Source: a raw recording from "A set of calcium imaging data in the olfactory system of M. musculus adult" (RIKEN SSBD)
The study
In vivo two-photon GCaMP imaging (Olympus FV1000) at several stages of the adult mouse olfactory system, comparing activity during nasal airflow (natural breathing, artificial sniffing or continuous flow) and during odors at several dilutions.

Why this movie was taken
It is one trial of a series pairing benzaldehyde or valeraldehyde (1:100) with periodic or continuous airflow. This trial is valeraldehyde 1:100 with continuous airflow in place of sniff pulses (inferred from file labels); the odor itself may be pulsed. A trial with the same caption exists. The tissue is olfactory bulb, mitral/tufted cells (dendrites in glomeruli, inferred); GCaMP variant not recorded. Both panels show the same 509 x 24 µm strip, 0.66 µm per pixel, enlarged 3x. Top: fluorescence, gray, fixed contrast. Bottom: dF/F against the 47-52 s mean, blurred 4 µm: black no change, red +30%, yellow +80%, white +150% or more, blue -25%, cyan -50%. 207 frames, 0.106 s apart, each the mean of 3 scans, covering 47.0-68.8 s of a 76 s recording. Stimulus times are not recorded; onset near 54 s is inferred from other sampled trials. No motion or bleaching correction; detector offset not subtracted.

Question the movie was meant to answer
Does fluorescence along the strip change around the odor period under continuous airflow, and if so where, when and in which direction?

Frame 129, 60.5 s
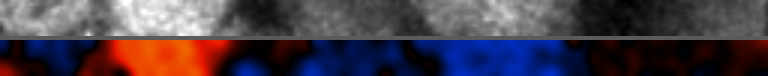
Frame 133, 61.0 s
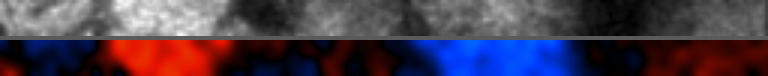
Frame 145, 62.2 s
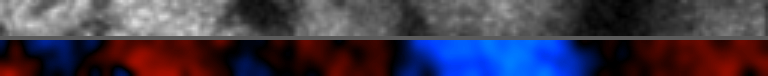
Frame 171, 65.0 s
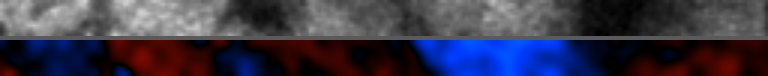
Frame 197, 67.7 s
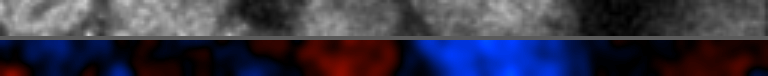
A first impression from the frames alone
Deep, slowly recovering loss of calcium signal after the odor in a glomerulus the odor first excited. Seen: the tuft goes from about 4% above baseline at 60.2 s to 25% below by 61.0 s and nearly 30% below by 62-63 s, then returns only to about 16% below by 68.8 s. Its borders hold and its neighbours do not fall with it. Established: a drop below rest requires ongoing resting calcium entry that can be removed. Inference: before the odor this glomerulus was tonically driven, probably by steady airflow or spontaneous input, and the odor left that drive adapted or inhibited for many seconds. The true loss may be larger because detector offset was not subtracted. The notes describe the drop, but its cause remains open.

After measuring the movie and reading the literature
Odor leaves one glomerulus dim for many seconds
After about six seconds of a smell that first excited it, one olfactory bulb glomerulus loses at least about 29% of its resting calcium signal within a second and is still low eight seconds later, with the same drop in 3 of 3 trials of that smell in one mouse.

The cause of this event is untested: no odor-free trial, red channel, input imaging or stimulus trace was available. The event itself is clear. The fourth glomerulus in the strip is excited by valeraldehyde, then loses a large part of its resting calcium signal within about a second of the odor's end, and is still low eight seconds later, in 3 of 3 trials of this odor.

The gray panel gives -43% and the color panel about -29%; the difference reflects an unknown black level, so about 29% is the safe minimum. The step is -37 percentage points where 0.6 s blocks vary by 2%. All 29 column bins fall, and movement is under one native pixel. Averaging, projection or clipping would not produce it. Two details of the first reading change. The signal oscillates at 1.66 Hz during the odor, and its troughs had already sunk to -17%. And neighbors change at the same moment: G3 rises by 20 points and G2 falls back toward rest.

The drop occurs with continuous airflow (2 of 2) and periodic airflow (1 of 1), so steady airflow is not required. With benzaldehyde there is no step in 2 of 2 continuous trials, but a smaller one in the periodic trial, and G4's relative resting brightness was lower in those trials. Selectivity for valeraldehyde is thus graded and confounded with resting level. G1 shows excitation followed by undershoot under benzaldehyde in 3 of 3 trials; G2, excited by both odors, never does. The effect depends on the glomerulus and odor and is not a general consequence of excitation.

The reader inferred a tonic drive left adapted or inhibited. A fall below rest fits a loss of ongoing activity; that steady airflow supplied it is not supported. The site, nose or bulb, stays open. The nearest work opened ties mitral/tufted suppression largely to reduced glutamate input (PMC8059884) but scored it only to 0.5 s after the odor; the long loss after excitation is what remains new.

A weaker lead: in the periodic valeraldehyde trial, G4's airflow-locked rhythm survives the drop at about the same size but shifts by about 150 degrees, while its neighbors stay put. Across both periodic trials, 3 of 5 excited glomerulus-odor pairs roughly invert and 2 do not. Tissue movement, or a mix of cells of opposite phase, could explain it, and there is one trial per odor.

Post-odor suppression and adaptation are known kinds of response. The likely source paper was not readable and may plot these trials. Repeated periodic trials with a red reference channel and input imaging in the same glomerulus would decide both questions.

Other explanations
Rivals 1-3 divide the site of the effect, given the best explanation; 4-5 are alternatives to it.
1. Receptor-neuron adaptation or loss of spontaneous or airflow-driven firing, in the nose (about 45% as site). For: larger with valeraldehyde; response declines across cycles; suppressed mitral/tufted calcium usually goes with reduced glutamate (PMC8059884). Against: airflow modulation remains, inverted; mixed inputs could still give that.
2. Bulbar inhibition: periglomerular, GABA-B, granule or interglomerular (about 40%). For: G3 rises as G4 falls; phase change is compatible with a shifted balance. Against: nothing presynaptic or inhibitory was recorded; long for fast GABA-A.
3. Odor or residual odor acting also as an inhibitor at the receptor (about 15%). For: troughs below rest during the odor. Against: not separable here.
4. Change of airflow mode at odor offset (under 10%). The 1.66 Hz oscillation under 'continuous' flow may be odor pulses or flow pulses; no trace says which. Against: same loss in periodic movie 16 and no step at offset in benzaldehyde continuous movies 9 and 10.
5. Movement, focus, bleaching, vessel absorption or pH (under 5%). Against: regional, 0.3-0.5 s onset, 0.97 repeat, little shift. For: no red channel; small texture loss in G1.
6. For the phase change only: (a) sniff-locked tissue movement or contamination unmasked when G4 dims (about 30%): post-odor G4 phase lies near that of the gap, G1 and G2; but gap modulation is about 0.007 units against 0.03 in G4, so additive spill is too small. (b) A mixture of cells with opposite phases, of which the dominant group falls silent (about 30%): region averages cannot exclude it.

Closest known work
Nearest opened: PMC8059884 (passages), glutamate and calcium imaging of mitral/tufted dendrites. Same: biphasic and suppressive glomerular responses; overt suppression often with reduced glutamate, attributed to reduced drive. Differs, and what is left as new: suppression was scored to 0.5 s after offset; here a glomerulus first excited stays far below rest for over 8 s. No post-odor airflow-phase change was seen in the passages read.
PMC13116878 (opened, passages): stable glomerulus-specific basal activity, partly driven by airflow and receptor-neuron spiking. Gives the resting signal that can be lost; no fast post-odor loss in the passages read.
PMC3578271 (opened, passages): OFF and inhibited calcium responses; juxtaglomerular cell bodies, inhibited cells often returning quickly at offset.
PMC7378796 (opened, passages): sniff-phase preferences and odor-evoked phase shifts, during rather than after odor.
PMC3610170 (opened, passages): habituating glomerular mitral/tufted signals; no sustained loss below rest found.
PMC5719977 (opened, passages): mitral cells adapt to background odor.
PMC4585128 (abstract only): habituation after a 30 s odor reflects reduced peripheral input.
PMC3761593, Patterson et al. 2013, odor afterimage: not in the open collection, not read; by title probably the nearest relative.

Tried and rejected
Flow-mode change as sole cause: spoken against by movies 16, 9 and 10. Lateral movement, frozen frames and bleaching: do not explain it. Deconvolution with an assumed 0.5 s decay was plotted but not used. Recovery fits for movies 9 and 10 failed (no recovery). The fixed-frequency phase fit was replaced by a fitted frequency. A general rule that responding glomeruli invert phase, stated in my first draft, is withdrawn: G2 with valeraldehyde and G4 with benzaldehyde do not. Strict odor specificity is withdrawn because of movie 12 and the differing resting levels. Odor-free trials were not among the movies offered. All ten searches were used.

